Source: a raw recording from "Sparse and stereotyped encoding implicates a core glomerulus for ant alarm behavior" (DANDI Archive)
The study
The authors image odour-evoked calcium signals in the antennal lobe, the brain's first smell centre, of living clonal raider ants (Ooceraea biroi), to ask how alarm pheromones are represented across glomeruli and how alike this is between individuals.

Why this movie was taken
It is one of many recordings covering alarm pheromones, general odorants and a paraffin oil control in several ants; it was not chosen for what it shows and may be uneventful. A worker 97-104 days into adulthood expresses GCaMP6s in olfactory sensory neurons (ObirOrco-QF2, 15xQUAS-GCaMP6s; also ie1-DsRed); brighter means higher calcium in their axons. The alarm pheromone 4-methyl-3-hexanol (48%) is given from 2.3 to 7.3 s. Right antennal lobe; up is lateral, right anterior, but the picture may be rotated or mirrored. Left: fluorescence, dim planes brightened. Right: rise over the first two volumes, black 0% or less to white +238%; falls are not shown, and movement or depth drift can cause speckle, patches or bright edges. Maximum projection of 8 of 33 planes (35-140 µm deep), so depth is lost; sideways shifts corrected, bleaching not. 40 frames, about 1.2 s apart, 0-47.18 s; 0.385 µm per pixel.

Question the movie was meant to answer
Does fluorescence in the antennal lobe change around the odour, and if so where, when and for how long?

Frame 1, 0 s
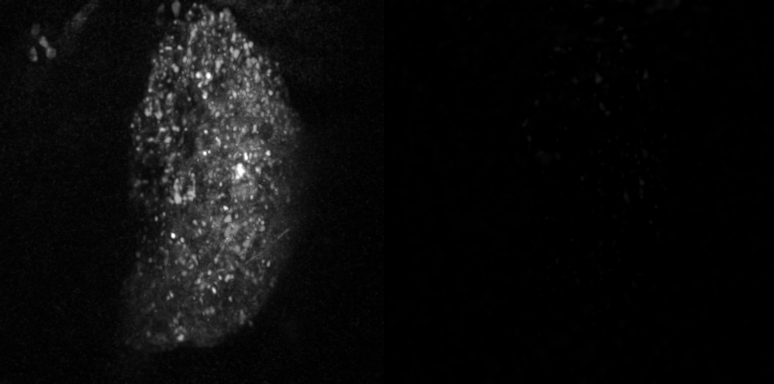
The antennal lobe is where olfactory sensory neurons from the antenna deliver their first message to the ant brain. Their axons enter through the antennal nerve and sort into glomeruli, about 500 in this species from other work, where they synapse onto projection neurons and local interneurons. In insects generally, axons sharing a receptor converge on one glomerulus, so an odour becomes a spatial pattern of active glomeruli. Here GCaMP6s sits in the Orco-expressing sensory axons, so a rise would report calcium entering their terminals as they fire, the input to the lobe rather than its output. 4-methyl-3-hexanol will test whether an alarm signal recruits few glomeruli or many, and how long that input lasts.

At 0 s the odour has not been given and the lobe is at rest. Its axons fill an elongated territory with a dim haze studded with bright puncta and small rings, probably dense axon bundles, swellings or glomerular rims, though some puncta may be autofluorescent. This uneven brightness reflects reporter level and axon density as well as resting calcium, so it does not identify active glomeruli. The rise map is almost empty, as expected because this volume helps define the baseline; its faint specks are noise or slight movement.

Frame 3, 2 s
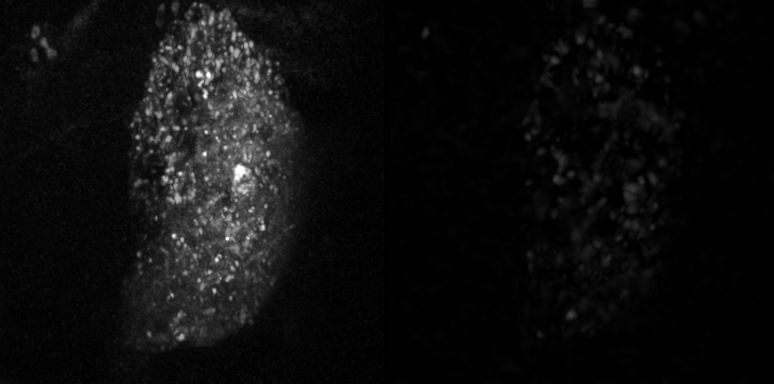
The sensory axons show no clear odour response yet; this volume falls almost exactly at odour onset (about 2.4 s against 2.3 s), and the vapour may have had little time to reach the antenna and drive spikes into the lobe. Faint rises are nevertheless scattered over the whole lobe, the most noticeable beside its brightest axon cluster, after a nearly empty map at about 1 s.

Tissue movement or a small shift in depth probably explains most of this. The fine pattern of rings and puncta has rearranged along with the rise, as though slightly different layers of axons were now in view, and a speck also appears among the separate bright bodies outside the lobe. Calcium entry into a few glomeruli just starting to respond could be hidden in this background. A real response should strengthen and stay confined to the same glomeruli while the odour flows. The first two volumes also look quieter partly because they define the baseline.

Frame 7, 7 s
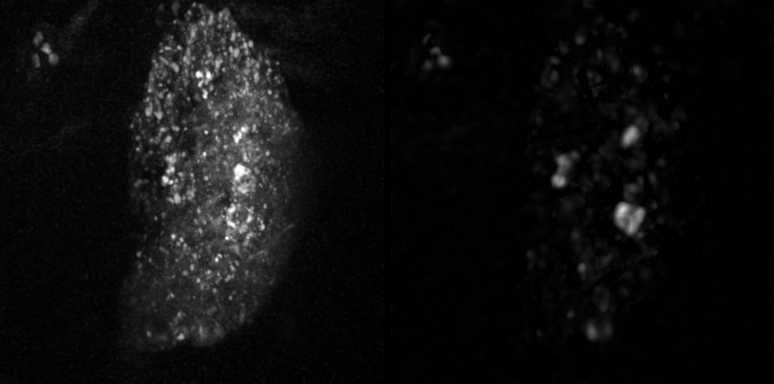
The alarm pheromone is now driving calcium into the sensory axons of a few glomeruli, while most of the lobe stays near rest. A polygonal glomerulus and a small oval one, on opposite sides of the brightest axon cluster along the lobe's long axis, emerge at about 6 s, 3.7 s after the odour command, and nearly triple by 7 s. A weaker patch appears near the lobe's broad end. Each brightens in place while the scattered speckle stays weak, which favours receptor-driven firing over drift. The delay probably includes vapour travel to the antenna.

The polygonal glomerulus is brightest at its rim, matching a ring of puncta in the fluorescence. In honeybees, sensory axon branches lie mainly in the outer region of each glomerulus (PMC4148592).

A two-lobed patch nearer the lobe's edge also strengthens, but it is a weaker candidate. Its puncta were already brightening before odour onset. In another trial of the same odour in this ant they were bright from the start and barely rose, although the polygon and oval responded. Movement or slow calcium unrelated to the odour could explain it. The bodies outside the lobe also rise, probably because that tissue moved.

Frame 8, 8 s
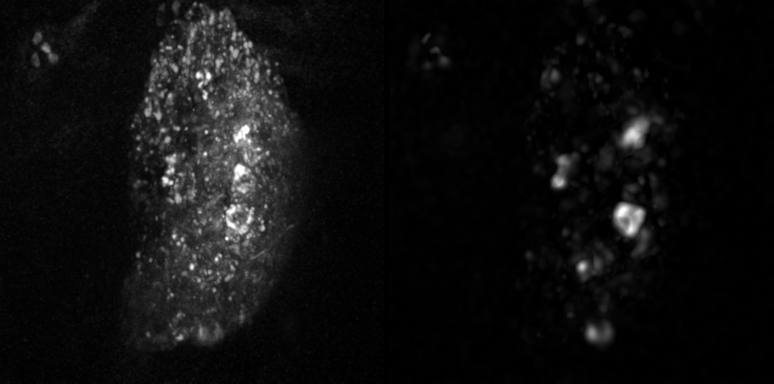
The sensory input is still growing and recruiting new territory about a second after the odour shut off at 7.3 s (this volume is at about 8.5 s). The polygonal glomerulus gains about half again along the same rim, and the broad-end patch nearly doubles. The oval site more than doubles: signal now extends to its outer side, and its puncta brighten in the fluorescence. Calcium does not diffuse between axons of different glomeruli, so this spread probably means that a neighbouring glomerulus, perhaps at another depth, has joined in. The doubtful two-lobed site gains more slowly, mostly at its compact end.

A small focus between the polygonal glomerulus and the broad end sharpens from a faint spot, and a weak crescent appears beside the polygon. Lingering vapour, continued receptor firing and slow GCaMP6s kinetics could each carry the rise past odour offset. The lobe's resting structure changes little in this step and its speckle stays weak, so movement alone explains these gains poorly. The bodies outside the lobe are a poor guide, because they shift independently of it.

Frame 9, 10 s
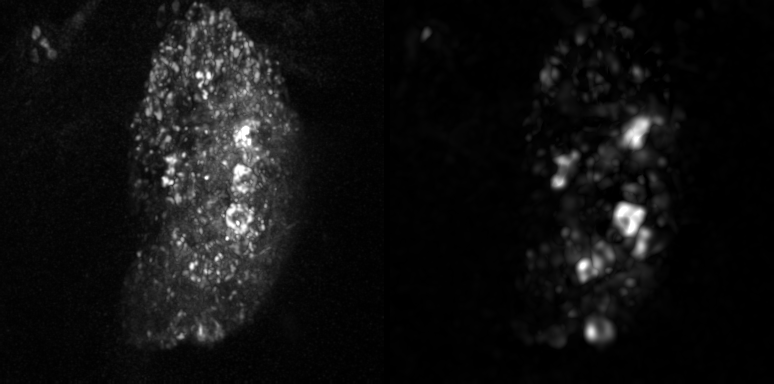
The sensory axons are still gaining calcium about 2.4 s after odour offset (this volume is at about 9.7 s), and the late-joining sites now gain most. The weak crescent beside the polygonal glomerulus has become a distinct two-part body, with more than twice the signal. The small focus toward the broad end has grown into a partial ring flanked by new patches, probably a glomerular shell with neighbours joining in. The polygon and oval site brighten by about a quarter and 40%, the broad-end patch by nearly two thirds. The two-lobed site also climbs, its broader part by about half.

Slow GCaMP6s decay can prolong a signal but poorly explains such strong new rises, so calcium is probably still entering through lingering vapour or persistent receptor firing; in flies, strong odour pulses leave sensory neurons firing after the pulse (PMC4994068). The late sites may have less sensitive receptors. GABA also restrains these terminals in flies (PMC4994068), so release from inhibition is another possibility.

Speckle has increased across the lobe and its resting structure has begun to change, so some of the weakest gains, and part of the two-lobed site's, could be depth drift. The strongest sites keep their places and shapes, which movement would not readily produce.

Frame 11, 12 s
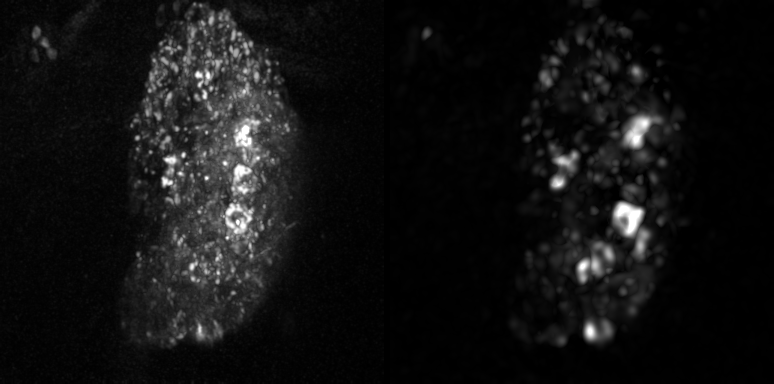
The sensory input has stopped climbing steeply and now sits near a plateau, 4.8 s after odour offset (this volume is at about 12.1 s). The polygonal glomerulus and the oval site hold nearly the same strength, though about a fifth of the polygon has reached the map's white ceiling, which hides further change in its rim. The late joiners part ways: the two-part body beside the polygon dims slightly, while the arc of the partial ring toward the broad end still gains. Axons of different glomeruli may thus differ in when their calcium turns over, perhaps through receptor sensitivity or odour unbinding. The two-lobed site keeps rising instead of levelling off, its broader part by a third.

A plateau means calcium entry is roughly balancing clearance, or that clearance and GCaMP6s unbinding are slow; the signal alone cannot show that the axons are still spiking at a steady rate.

Weak rises keep spreading as small grains at the narrow end and as haze at the broad end, while the resting structure drifts further from its starting pattern. This fits gradual depth drift better than new glomeruli, though weak broad activation remains possible. The same drift could feed the two-lobed site's continuing gain.

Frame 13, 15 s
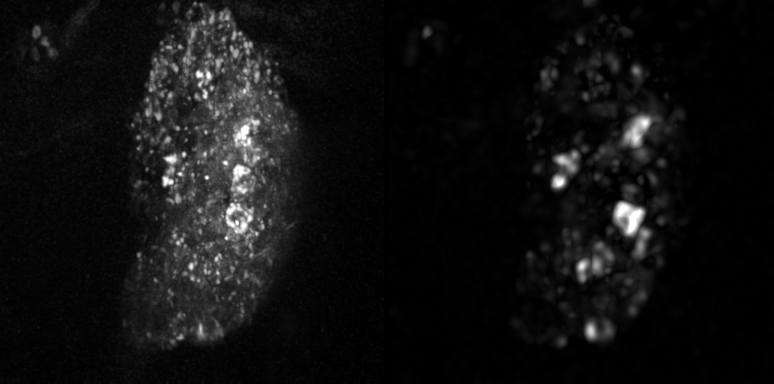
The sensory input stays near its plateau to about 13 s and then dips in a single step by 14.5 s, 7.2 s after odour offset. The broad-end patch and the partial ring each lose about a fifth in that step. The oval site and the two-part body lose about a seventh, and the polygonal glomerulus and the compact end of the two-lobed site hardly change. Calcium clearance may be starting to overtake entry.

However, speckle at the narrow end drops by more than a quarter in the same step and regroups into small rings, while the fine resting pattern becomes more like that at the start. A small tissue shift back toward the original depth therefore probably accounts for part of the dip. The order of decay is also unsafe to read: the broad-end patch, already present at 7 s, falls as much as the late-joining ring, and part of the polygon's rim still lies above the map's ceiling, where a small decline would not show. This volume therefore does not establish that the late-joining glomeruli fade first, or that the polygon's receptors are the most persistent.

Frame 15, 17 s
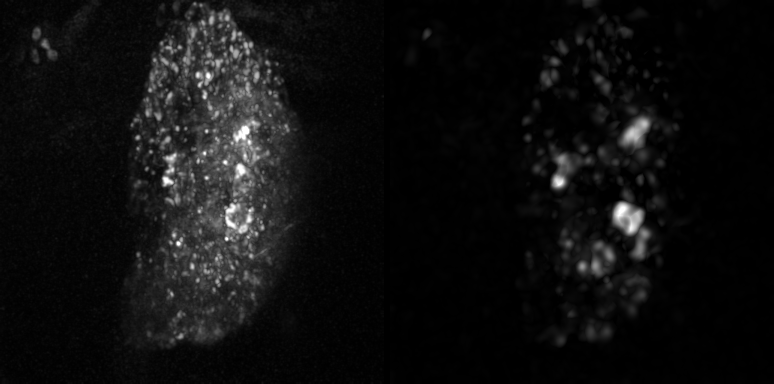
The sensory axons probably continue their slow decline, but most of the drop seen here looks like a change in which tissue is sampled. Little changes from about 14.5 to 15.7 s. Then, in the single volume ending at about 16.9 s (9.6 s after odour offset), the broad-end patch almost vanishes, the bright spot flanking the partial ring shrinks, and one part of the two-lobed site dims while its compact end stays bright.

Resting structure changes in the same step: a ring of puncta between the polygonal glomerulus and the brightest axon cluster loses its outline, bright puncta at the broad end disappear, and a faint ring-shaped patch appears nearby. A small depth shift explains these together better than sudden calcium clearance, so the fades cannot be timed as true offsets.

The polygon remains strongest, slightly dimmer along its rim, and the oval site also weakens. Their persistence in place suggests that odour-evoked calcium still outlasts the stimulus there.

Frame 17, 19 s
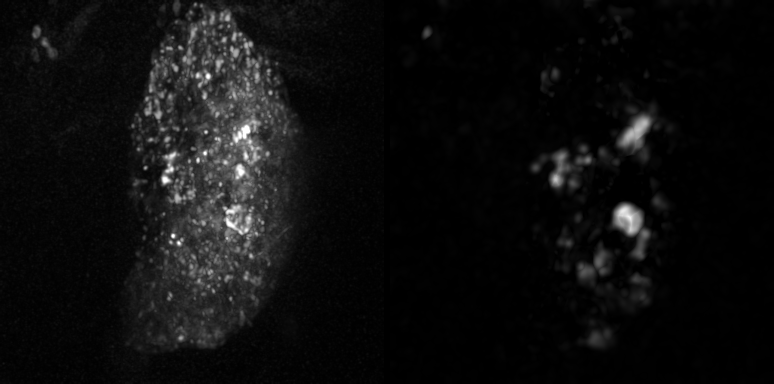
The odour-evoked calcium still persists in the strongest glomeruli, 12.1 s after odour offset (this volume is at about 19.4 s), although the map around them changes abruptly. Between about 16.9 and 18.2 s the speckle and the broad-end patch recover slightly. Within the next volume the speckle over the narrow end nearly disappears, and the compact end of the two-lobed site loses about a third as the site breaks into grains. The polygonal glomerulus dims modestly and looks rounder, its ring of puncta less open in the fluorescence, and the partial ring becomes a few separate blobs.

Simultaneous changes in responding and non-responding tissue point to another depth shift. Here the fine resting pattern is closer to the start of the movie than at any time since about 8 s, so the brain has moved back near its original depth rather than drifting steadily one way. That makes this volume one of the fairest comparisons with baseline. The polygon and the oval site remain strongly raised in it, so slow clearance or continued firing still sustains calcium there. The two-lobed site keeps a rise too, so depth alone explains its signal poorly, though part of its earlier brightness came from the drifted position.

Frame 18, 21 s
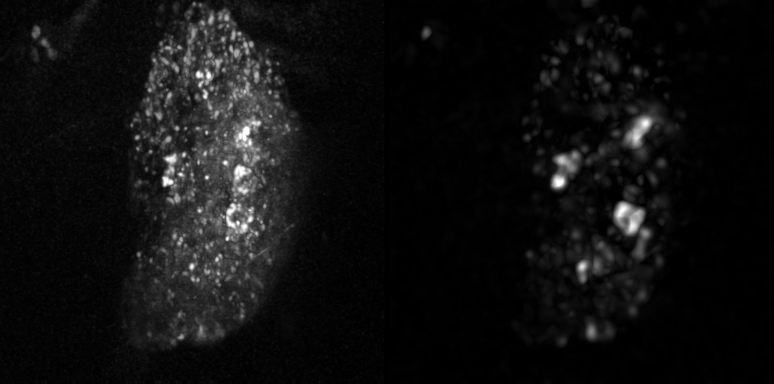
The sensory axons still hold odour-evoked calcium in the core glomeruli 13.3 s after odour offset (this volume is at about 20.6 s), and signal that seemed lost at 19 s is back. Within one volume the compact end of the two-lobed site becomes bright again, the polygonal glomerulus regains its angular rim and darker core, and the bright spot at the partial ring doubles. The oval site and the broad-end patch gain more modestly.

A fresh burst of firing could do this, but speckle returns across both ends of the lobe and the polygon's ring of puncta reopens in the fluorescence in the same step. The resting pattern also departs again from that of the first volumes. The brain has therefore probably slipped back to the drifted depth it held before 19 s. The two-lobed site's drop was then not an offset, but its rebound is not new input either: its brightness depends on where the tissue sits, and the value at 19 s is the better match to baseline. The polygon and the oval site change by less than a tenth across the move, so their signals are the more dependable. Slow clearance and continued receptor firing both remain possible.

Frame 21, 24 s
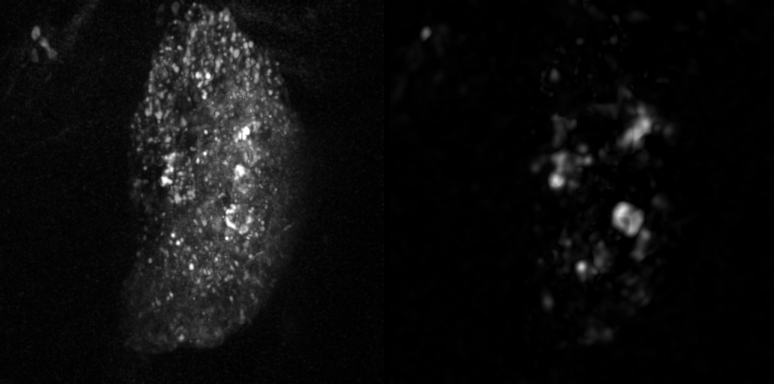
The strongest glomeruli still hold odour-evoked calcium in their sensory axons 16.9 s after odour offset (this volume is at about 24.2 s), but it is draining. From about 20.6 to 23.0 s the polygonal glomerulus and the oval site lose about a tenth and the two-part body nearly a fifth, while the surroundings stay steady. Such slow loss fits gradual clearance, perhaps partly offset by continuing receptor firing.

The last volume then changes abruptly: speckle vanishes from most of both ends of the lobe, the broad-end patch fades, and the two-lobed site's compact end dims while faint new patches appear around it. Fine puncta also rearrange in the fluorescence, back toward the pattern at the start, so the brain has again moved near its original depth. The polygon and the oval site drop by about a sixth in this step, so they depend on depth too.

The useful comparison is with 19.4 s, when the tissue lay at a similar depth. Between those two volumes the polygon, the oval site and the two-part body each lose about a fifth in 4.8 s. Calcium is therefore declining in all three, most likely at similar rates.

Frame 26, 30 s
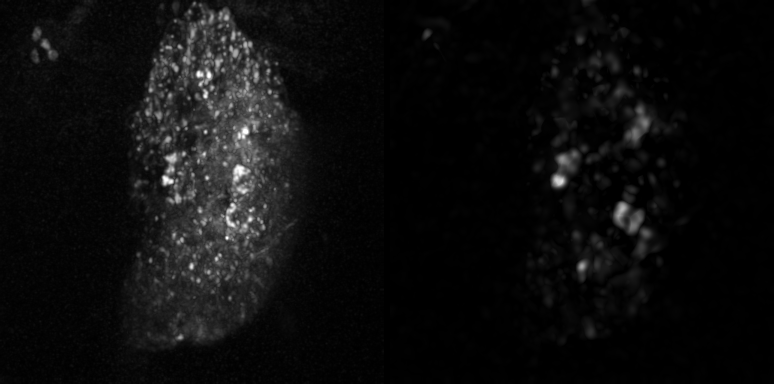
The odour-evoked calcium is now draining slowly from the sensory axons, still without reaching rest 22.9 s after odour offset (this volume is at about 30.2 s). From about 25 to 29 s the polygonal glomerulus loses over a quarter of its signal and the oval site a fifth, by small steps, while their surroundings keep a resting pattern close to that at the start. That gradual loss looks like clearance outpacing calcium entry rather than a depth shift. The compact end of the two-lobed site does not fade over the same seconds. Its axons may clear calcium more slowly or still be driven, but its rise may also have a cause other than the odour.

The last step is different, though milder than the abrupt shifts at 19 and 24 s. Speckle returns across both ends of the lobe, the oval site dims and breaks up, and the polygon's core opens into a dark cleft as its nearby puncta rearrange, although the polygon's overall signal holds. The brain has probably begun to drift again, so the oval site's final drop overstates its decay. The two-part body regains a little, which fits drift better than renewed firing.

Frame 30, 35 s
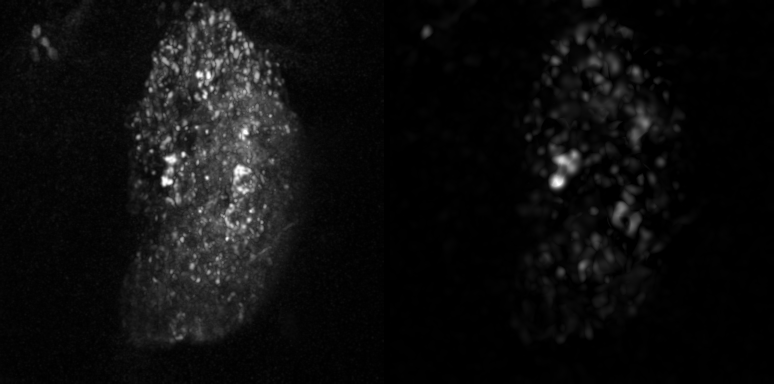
The sensory axons of the polygonal glomerulus and the oval site keep losing signal, yet a residue remains 27.8 s after odour offset (this volume is at about 35.1 s). The polygon falls by about a third in small steps around its dark cleft, and its ring of puncta also fades in the fluorescence; the oval site loses less. Calcium clearance and gradual receptor deactivation would both produce this, though a slow change in the depth sampled probably contributes.

The two-lobed site does the opposite. Its compact end dips at about 31 s and then brightens by nearly half, and its broader part gains until the site is clearly the strongest in the lobe. Renewed firing there is possible, but over the same seconds grains more than double over the narrow end, and the lobe's resting pattern drifts away from that of the first volumes. Slow depth drift is therefore the likelier cause of this gain.

The gain weakens any reading of its earlier steadiness as slow clearance or continued drive: the site depends too strongly on depth to time a response.

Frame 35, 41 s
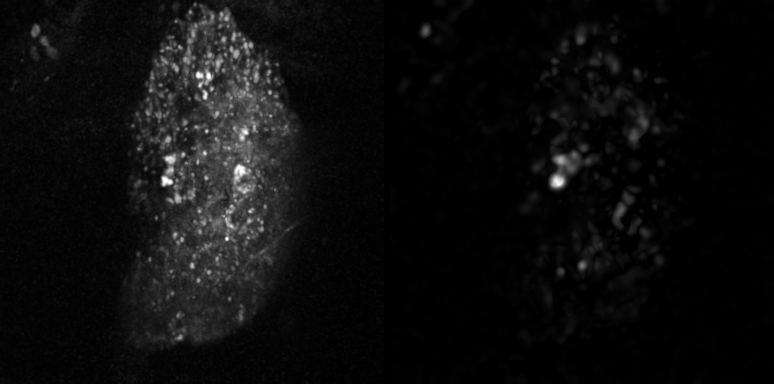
The sensory axons of the polygonal glomerulus keep losing signal 33.8 s after odour offset (this volume is at about 41.1 s), but they are not back at rest. The glomerulus's signal roughly halves over these six seconds. Its two arms hold until about 36 s. Then the arm farther from the two-lobed site nearly disappears, leaving a dim strip of the rim, while the oval site loses about a third. Calcium clearance should lower one glomerulus's axons fairly evenly, so this lopsided loss probably mixes decay with a change in the depth sampled.

The broader part of the two-lobed site gives back its recent gain from about 38 s, together with the grains of the narrow end, as the resting pattern returns partway toward that of the first volumes. That shared reversal supports drift over renewed firing, although uncorrected bleaching would also lower the signal. A faint patch at the lobe's margin beside this site, clearest from 39 s, also fits a shift.

The compact end stays brightest throughout. Lasting calcium is possible there, but so is a persistent offset in sampled tissue.

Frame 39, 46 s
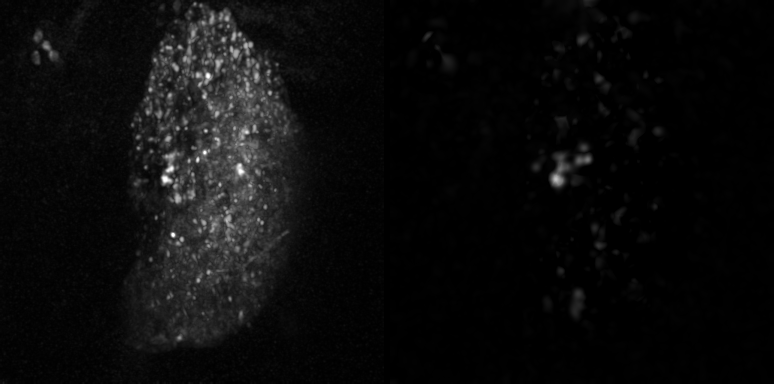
The sensory axons of the polygonal glomerulus and the oval site have now come back close to rest, 38.7 s after odour offset (this volume is at about 46.0 s). From about 41 to 45 s the polygon's last strip of rim dims slightly, and the oval site fades and loses its outline, while speckle strengthens over much of the lobe as the depth sampled wanders.

The last volume is an abrupt shift. Most speckle vanishes, the polygon's strip shrinks to a trace, and the brightest axon cluster loses its attached ring of puncta in the fluorescence. A faint pair of patches appears near the broad end. The sudden drop itself is not an offset, but it is informative: the resting pattern is again close to that of the first volumes, as at 19, 24 and 28 s. At that depth the polygon held a strong rise at 19 s, more than half of it at 28 s, and almost nothing now, so its calcium has largely cleared in between.

The two-lobed site breaks up, yet its compact end stays raised at nearly its 19 s level. A depth offset alone explains that poorly; lasting calcium or local deformation of the tissue could both do it.

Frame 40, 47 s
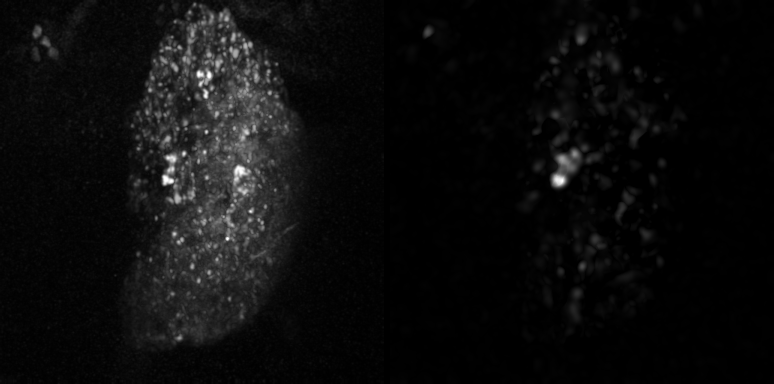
The sensory axons end the recording with only a trace of signal at the polygonal glomerulus and the oval site, 39.9 s after odour offset (this volume is at about 47.2 s). In this single step the two-lobed site pulls back together and its compact end brightens. Speckle also returns over most of the lobe, the brightest axon cluster regains its ring of puncta, and a body outside the lobe brightens. Tissue slipping away from its original depth again explains all of this better than new firing so long after the odour.

Overall, the alarm pheromone drove calcium into a small set of glomeruli, rising from about 6 s, near plateau by 11-12 s and fading over tens of seconds until the polygon and the oval site were close to rest by 46 s. Slow clearance, lingering vapour and persistent receptor firing cannot be separated here. Depth shifts and uncorrected bleaching leave exact durations unknown. The two-lobed site, which began brightening before the odour and never returned to rest, cannot be counted as a secure odour response.

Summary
Olfactory sensory axons carry odour signals from the antenna into glomeruli of the antennal lobe. GCaMP6s reports calcium in these axons, so this movie shows the lobe's input. At 0 s the lobe was at rest, and at 2 s it showed only scattered speckle, probably movement. During 4-methyl-3-hexanol (2.3-7.3 s), a polygonal glomerulus and an oval site rose from about 6 s, with a weaker patch at the broad end by 7 s. A two-lobed site also brightened, but its puncta began to do so before the odour.

Input kept growing after the odour stopped. By 10 s a two-part body beside the polygon and a partial ring toward the broad end had joined, and the response was near plateau by 11-12 s. The polygon and oval site then declined over tens of seconds. Slow clearance, lingering vapour and continued receptor firing could each prolong the signal. The brain repeatedly changed depth, most abruptly at about 2, 19-21, 24 and 46-47 s. Around 19, 24-29 and 46 s it lay near its starting depth, giving the fairest comparisons.

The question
Largely answered. Fluorescence changes around the odour: a few separate sites, probably glomeruli, brighten from about 6 s, pass half their peak between about 7.4 s (polygon) and 9.1 s (partial ring), and are near plateau by 11-12 s, while most of the lobe stays weak. In volumes near the starting depth, the polygon's mean rise is 94% at 19 s, 76% at 24 s, 56% at 28 s and 3% at 46 s, and the oval site follows (84, 68, 57 and 7%). The response therefore outlasts the odour by more than 20 s and is nearly gone within 39 s; bleaching and imperfect depth matching prevent an exact offset. In another trial of the same odour in this ant, the polygon, oval, partial ring and broad-end patch rose again, but the two-lobed site barely did. With 3% 4-methyl-3-heptanone the polygon's territory rose while the oval site did not. The clonal raider ant's own identified alarm pheromone is a blend of 4-methyl-3-heptanone and 4-methyl-3-heptanol (PMC9941220), so 4-methyl-3-hexanol may act through receptors tuned to these relatives. Without the paraffin oil control, an effect of the air pulse or solvent is not excluded.

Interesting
1. Some sites rise mainly after odour offset. The two-part body and partial ring gain most between 8 and 10 s, and in the second trial the partial ring again lagged the polygon by nearly 2 s. Whether they also fade earlier cannot be told, because their first drops coincide with depth shifts. Less sensitive receptors or release from presynaptic inhibition could explain the lag. Confidence is good that the delay is neural, low about its cause. Test: vary concentration, monitor vapour and block GABA receptors.

2. The polygon's rim outshines its core from 7 to 12 s, with the darkest core at roughly half the rim's rise, perhaps because sensory terminals concentrate in the outer region, as in honeybees (PMC4148592). Confidence is moderate; projection over depth and later changes in core shape complicate it. Test: image single planes and label sensory axons and projection neurons together.

3. The two-lobed site's compact end stays raised about 40 s after offset, even when the surrounding tissue lies near its starting depth. Its puncta were brightening before the odour, and in the second trial they were bright from the start and rose at most about 19%. Slow spontaneous calcium or local deformation of the tissue is as likely as lasting odour input. Confidence that it is an odour response is low. Test: use three-dimensional motion correction, a calcium-insensitive reference and no-odour trials.

